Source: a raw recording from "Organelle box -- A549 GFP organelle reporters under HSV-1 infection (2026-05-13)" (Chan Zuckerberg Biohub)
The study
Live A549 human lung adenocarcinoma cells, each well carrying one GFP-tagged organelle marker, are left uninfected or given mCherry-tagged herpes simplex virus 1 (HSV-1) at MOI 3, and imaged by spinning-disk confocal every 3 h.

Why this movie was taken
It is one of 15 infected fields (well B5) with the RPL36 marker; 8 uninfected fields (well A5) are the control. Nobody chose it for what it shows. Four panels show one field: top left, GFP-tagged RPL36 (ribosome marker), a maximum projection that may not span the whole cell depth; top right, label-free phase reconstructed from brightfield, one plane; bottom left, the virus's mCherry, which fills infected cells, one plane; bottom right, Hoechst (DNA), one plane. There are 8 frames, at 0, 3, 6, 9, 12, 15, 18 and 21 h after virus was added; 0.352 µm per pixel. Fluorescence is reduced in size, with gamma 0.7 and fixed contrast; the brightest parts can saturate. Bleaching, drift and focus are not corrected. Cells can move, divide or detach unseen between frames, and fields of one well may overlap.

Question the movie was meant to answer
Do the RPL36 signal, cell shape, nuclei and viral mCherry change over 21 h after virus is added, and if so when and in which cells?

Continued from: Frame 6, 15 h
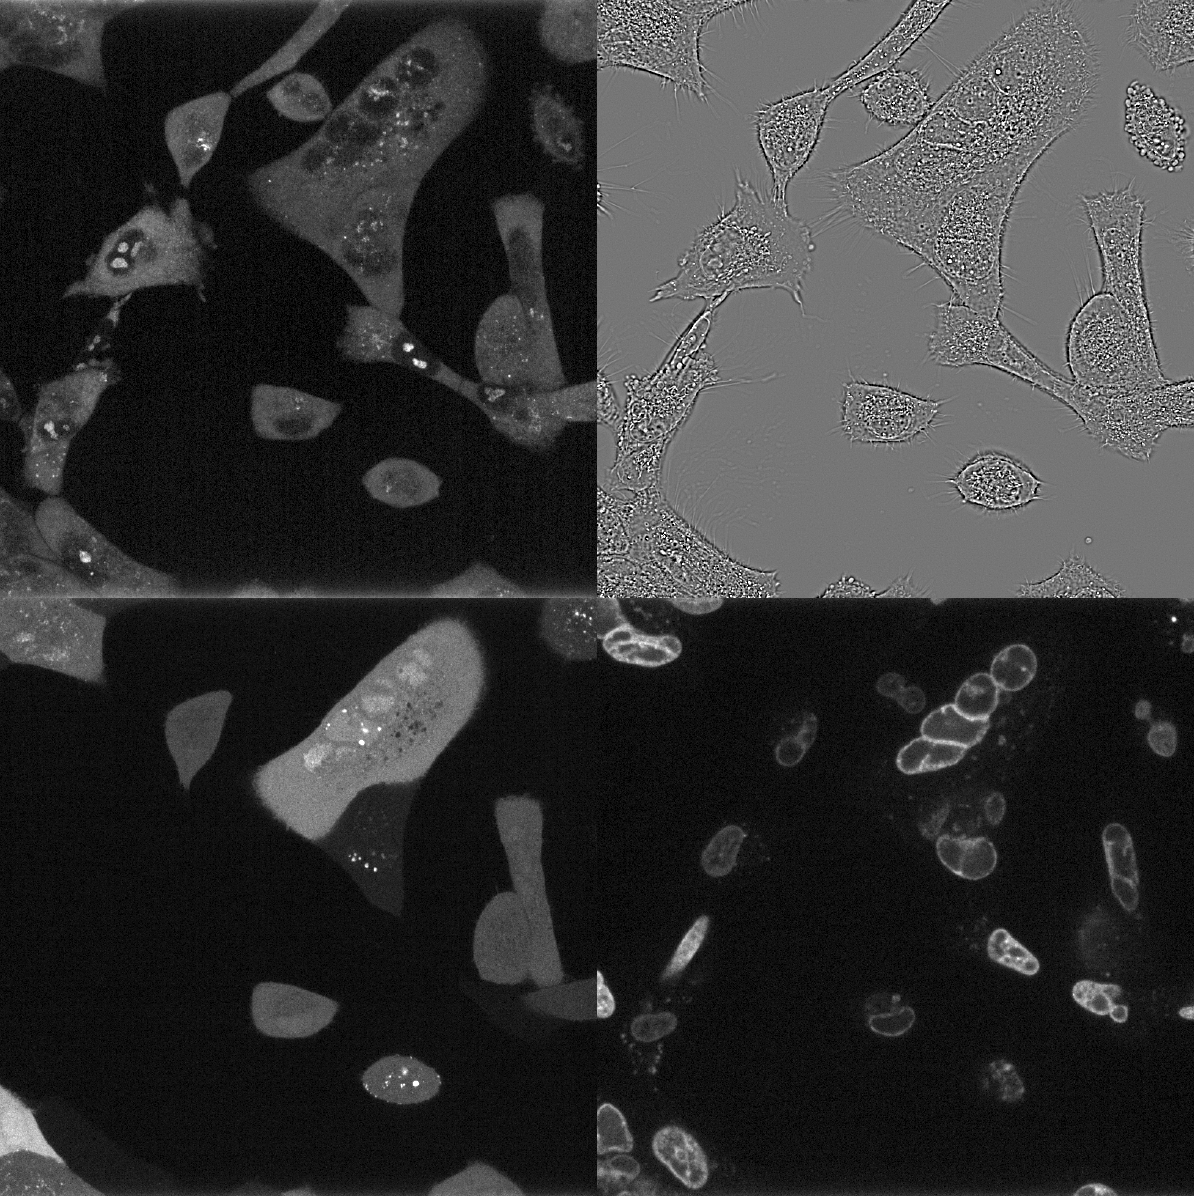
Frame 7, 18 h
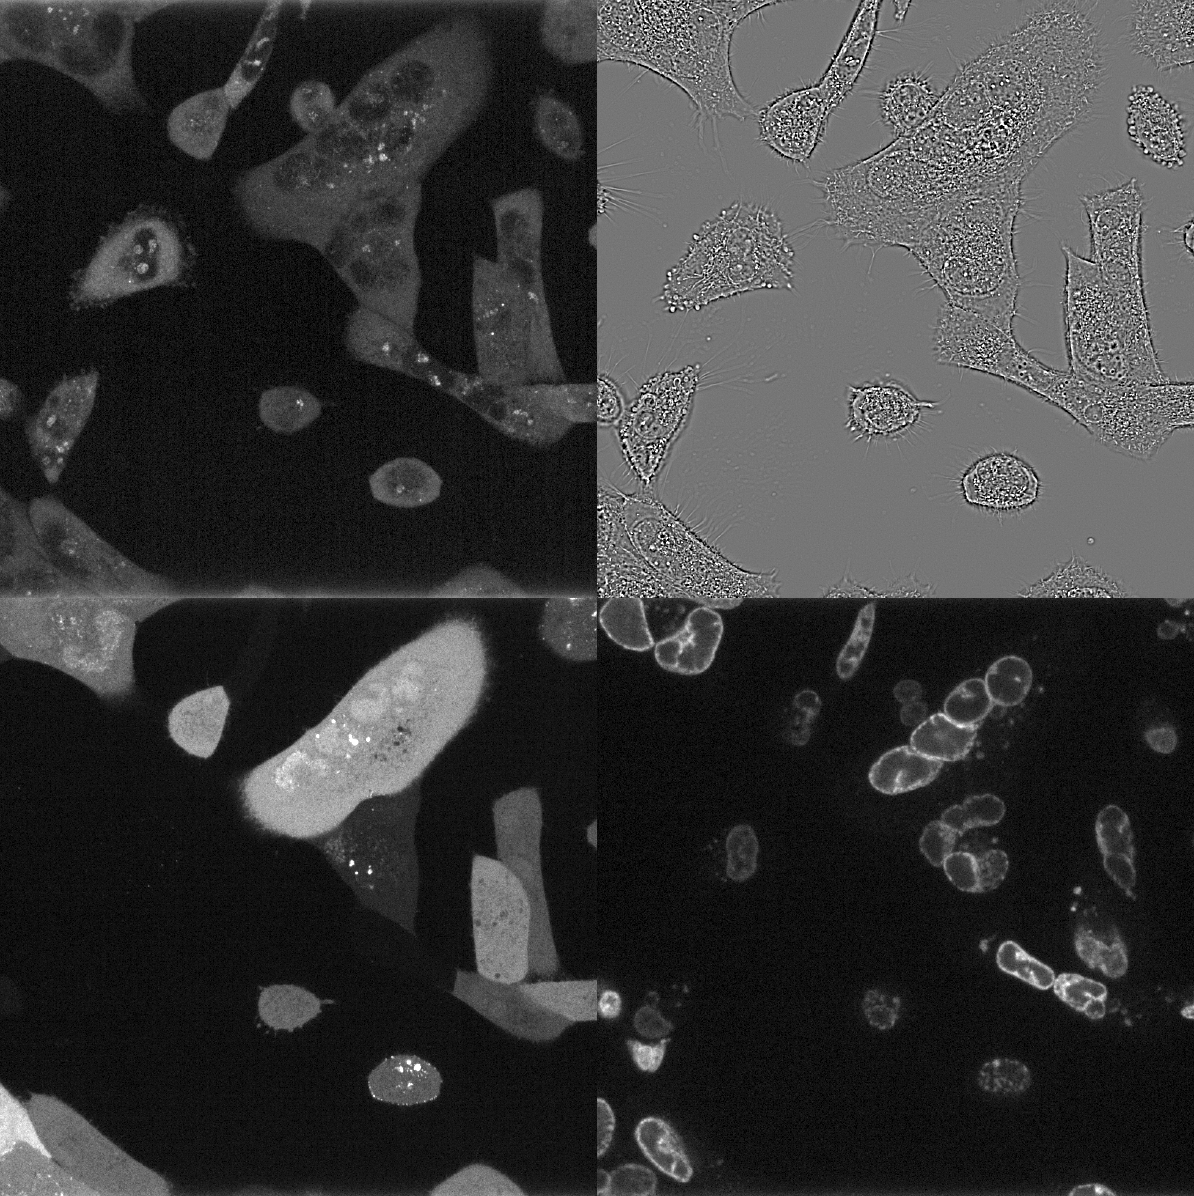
Infection is spreading through the slower cells. The right-hand cell of the central pair is now strongly mCherry-positive, while its partner is barely above background; yet in both, bright RPL36 nucleoli have broken into smaller, dimmer spots and Hoechst outlines hollowed nuclei. In the partner, DNA-poor holes preceded this nucleolar loss, and both have run ahead of the reporter. It is therefore probably infected, with replication compartments displacing chromatin and 60S assembly failing before much reporter accumulates. In the kite-shaped cell the order is reversed: it kept a bright nucleolus while clearly mCherry-positive, and only now, brighter and contracted, has it lost it. A lower-left cell likewise loses its nucleolar spot as mCherry climbs.

The rounded neighbour has respread and overtaken the elongated cell in mCherry, with small mCherry-free holes resembling vacuoles, so rounding was not irreversible. The syncytium's mCherry rises by about half, much more slowly than before, while its row of nuclei swells by about a quarter in cross-section, as viral DNA and protein probably fill them. It remains separate from the body below.

The ruffled left cell has withdrawn its ruffles and become beaded at its edge, with smaller, rounder nucleoli. With only a few mCherry specks, and no diffuse mCherry or hollowed chromatin, early infection or another stress could explain this. The blebbing cell persists, still negative.

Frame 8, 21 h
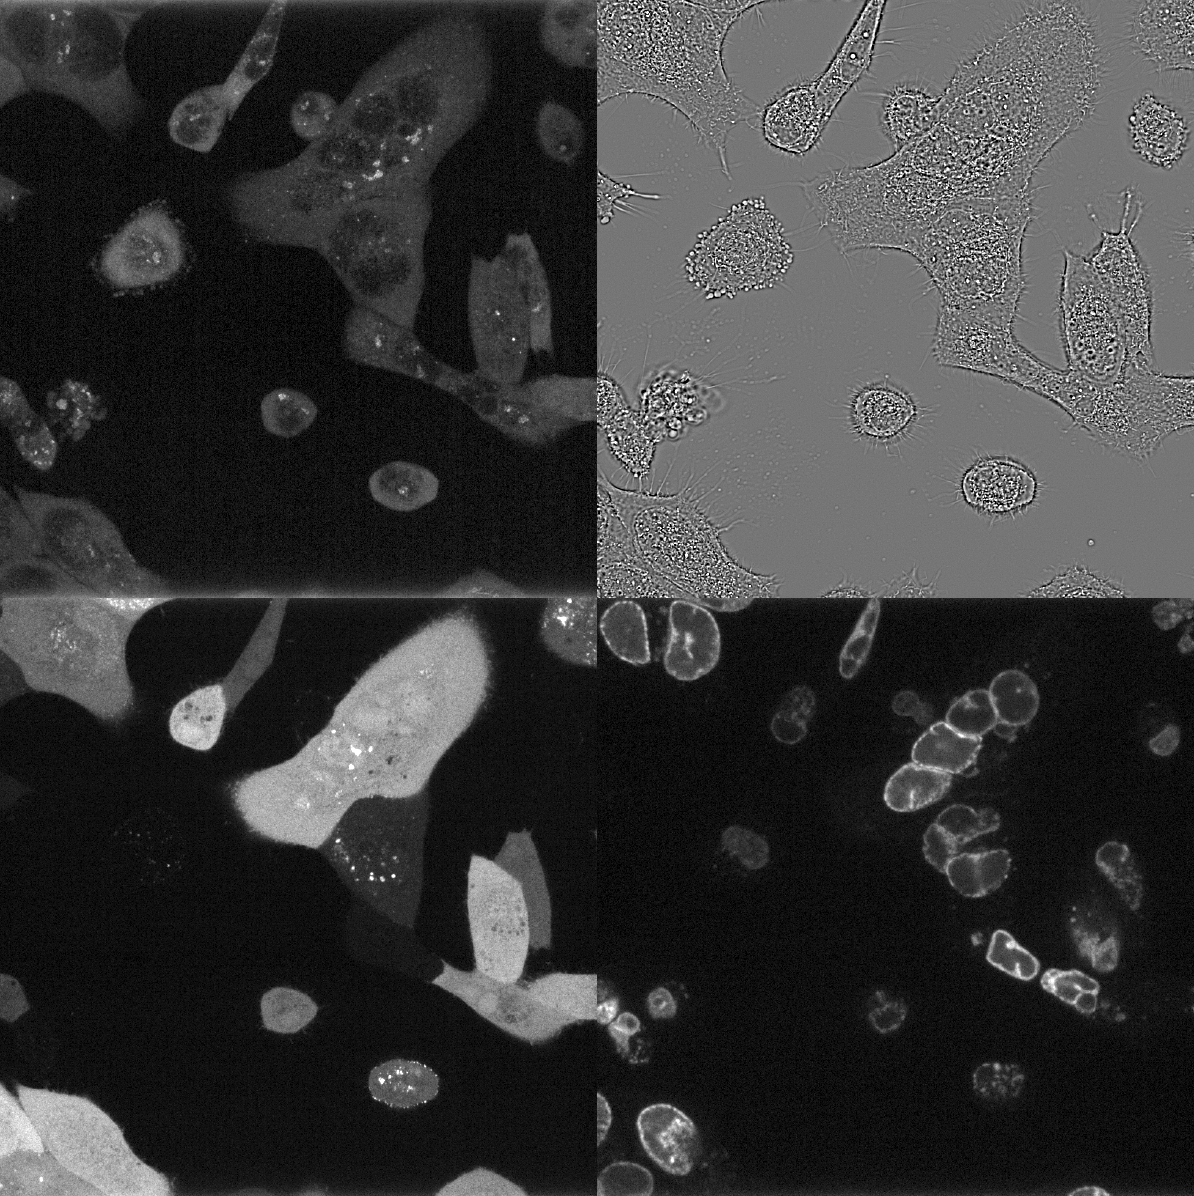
Late viral expression is still climbing in the slower cells, while the syncytium has nearly levelled off. mCherry rises sharply in the lower-left cells, the right-hand cell of the central pair and the kite-shaped cell, which now also has mCherry-free holes resembling vacuoles. The kite-shaped cell's slender neighbour becomes clearly positive. The other central cell is just above background, supporting the suspicion that its nucleolar loss reflected infection.

Infected cells are also losing adhesion: the elongated right-hand cell has narrowed, leaving retraction fibres, and its chromatin looks patchier. The sharp mCherry steps at many contacts show that most neighbours have not fused.

Death and damage also occur without visible reporter. One cell of the left-edge pair has collapsed into blebs without clear mCherry, suggesting apoptosis or early infection-related death. The formerly ruffled cell is rounder and beaded; its nucleoli have shrunk and its nucleoplasm no longer looks dark. Its few mCherry specks, without diffuse signal, do not establish infection.

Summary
RPL36 joins pre-60S ribosomal subunits in nucleoli, then works in cytoplasmic ribosomes. At 0–3 h, bright nucleoli in mostly dark nuclei and a diffuse cytoplasmic signal show this route intact, with viral mCherry at background. By 6 h, many cells had retracted and RPL36 sorting had blurred in some, while cells in two uninfected fields kept spreading. At 9 h, the first cells made detectable mCherry as Hoechst showed chromatin pushed to the nuclear rim, probably by viral replication compartments. By 12 h, an apparent four-nucleus syncytium shared mCherry evenly, and two joined cells below it had probably merged into a second body. By 15 h, the syncytium's mCherry had roughly tripled, its nuclei were thin-rimmed shells and its nucleoli were mostly specks; the nuclei swelled mainly from 15 to 18 h. From 15 to 21 h, slower cells followed a similar course, though not always in the same order, while the syncytium nearly levelled off. Probably the virus reorganized each nucleus and disrupted 60S assembly, while cytoplasmic ribosomes, though dimmer in RPL36, remained to translate viral messages. Most infected cells stayed attached to 21 h, though many had contracted. A few cells without clear mCherry blebbed or collapsed.

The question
Largely answered at field level, less so cell by cell. All four readouts change. Retraction and blurred RPL36 sorting appear in some cells at 6 h; mCherry and clear chromatin margination appear at 9 h, mCherry is strong in many cells by 15 h, and it reaches most remaining cells by 21 h. Cell cover fell from about 73% of the field at 3 h to 53% at 6 h and 35% at 21 h, but rose to over 90% in two uninfected fields, which kept bright nucleoli, dark nucleoplasm and unhollowed chromatin throughout. Typical RPL36 brightness within cells fell by about 40%, as in a second infected field, against about 15% in the uninfected ones, so bleaching explains only part of the dimming; lost ribosomal protein, spreading and focus are not separated. Nucleolar loss broadly accompanies infection. The syncytium and the central pair show the sequence best. What drives blebbing and collapse in individual mCherry-negative cells stays open, because 3 h gaps hide events, mCherry lags infection, single planes sample nuclei unevenly, and these uninfected fields come from one well.

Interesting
First, nuclear change and reporter are not tightly ordered. Nucleoli broke up before mCherry was obvious in the rounded neighbour at 12 h and the left cell of the central pair at 18 h, and that pair cell had DNA-poor holes at 15 h with bright nucleoli and no reporter. The kite-shaped cell did the opposite, keeping a bright nucleolus while mCherry rose. In other work HSV-1 redistributes nucleolar proteins by several routes, only some needing the viral protein UL24 [PMC3019417], so nucleolar timing may vary with the viral programme; slow mCherry maturation may also contribute. I am fairly sure the order varies. Staining for ICP4, ICP8 and fibrillarin, and blocking viral DNA synthesis with acyclovir, would separate these.

Second, the syncytium keeps a sharp mCherry step against the body below from 12 to 21 h, although that body probably arose by merger too, so fusion seems selective. Either membrane state or glycoprotein display might differ. A second infected field also forms a multinucleate, evenly filled body by 12 h. I am fairly sure of the barrier, less sure of the mergers. Faster imaging with a membrane dye, or gB-blocking antibody, would test it.

Third, some cells carry mCherry puncta with little diffuse signal, notably that lower body at 12 h and the formerly ruffled cell at 21 h. These could be lysosomes holding mCherry taken up from neighbours or virus-related aggregates; autofluorescence alone is less likely, because the uninfected fields stay at background. I am unsure. LysoTracker and capsid staining would distinguish them.

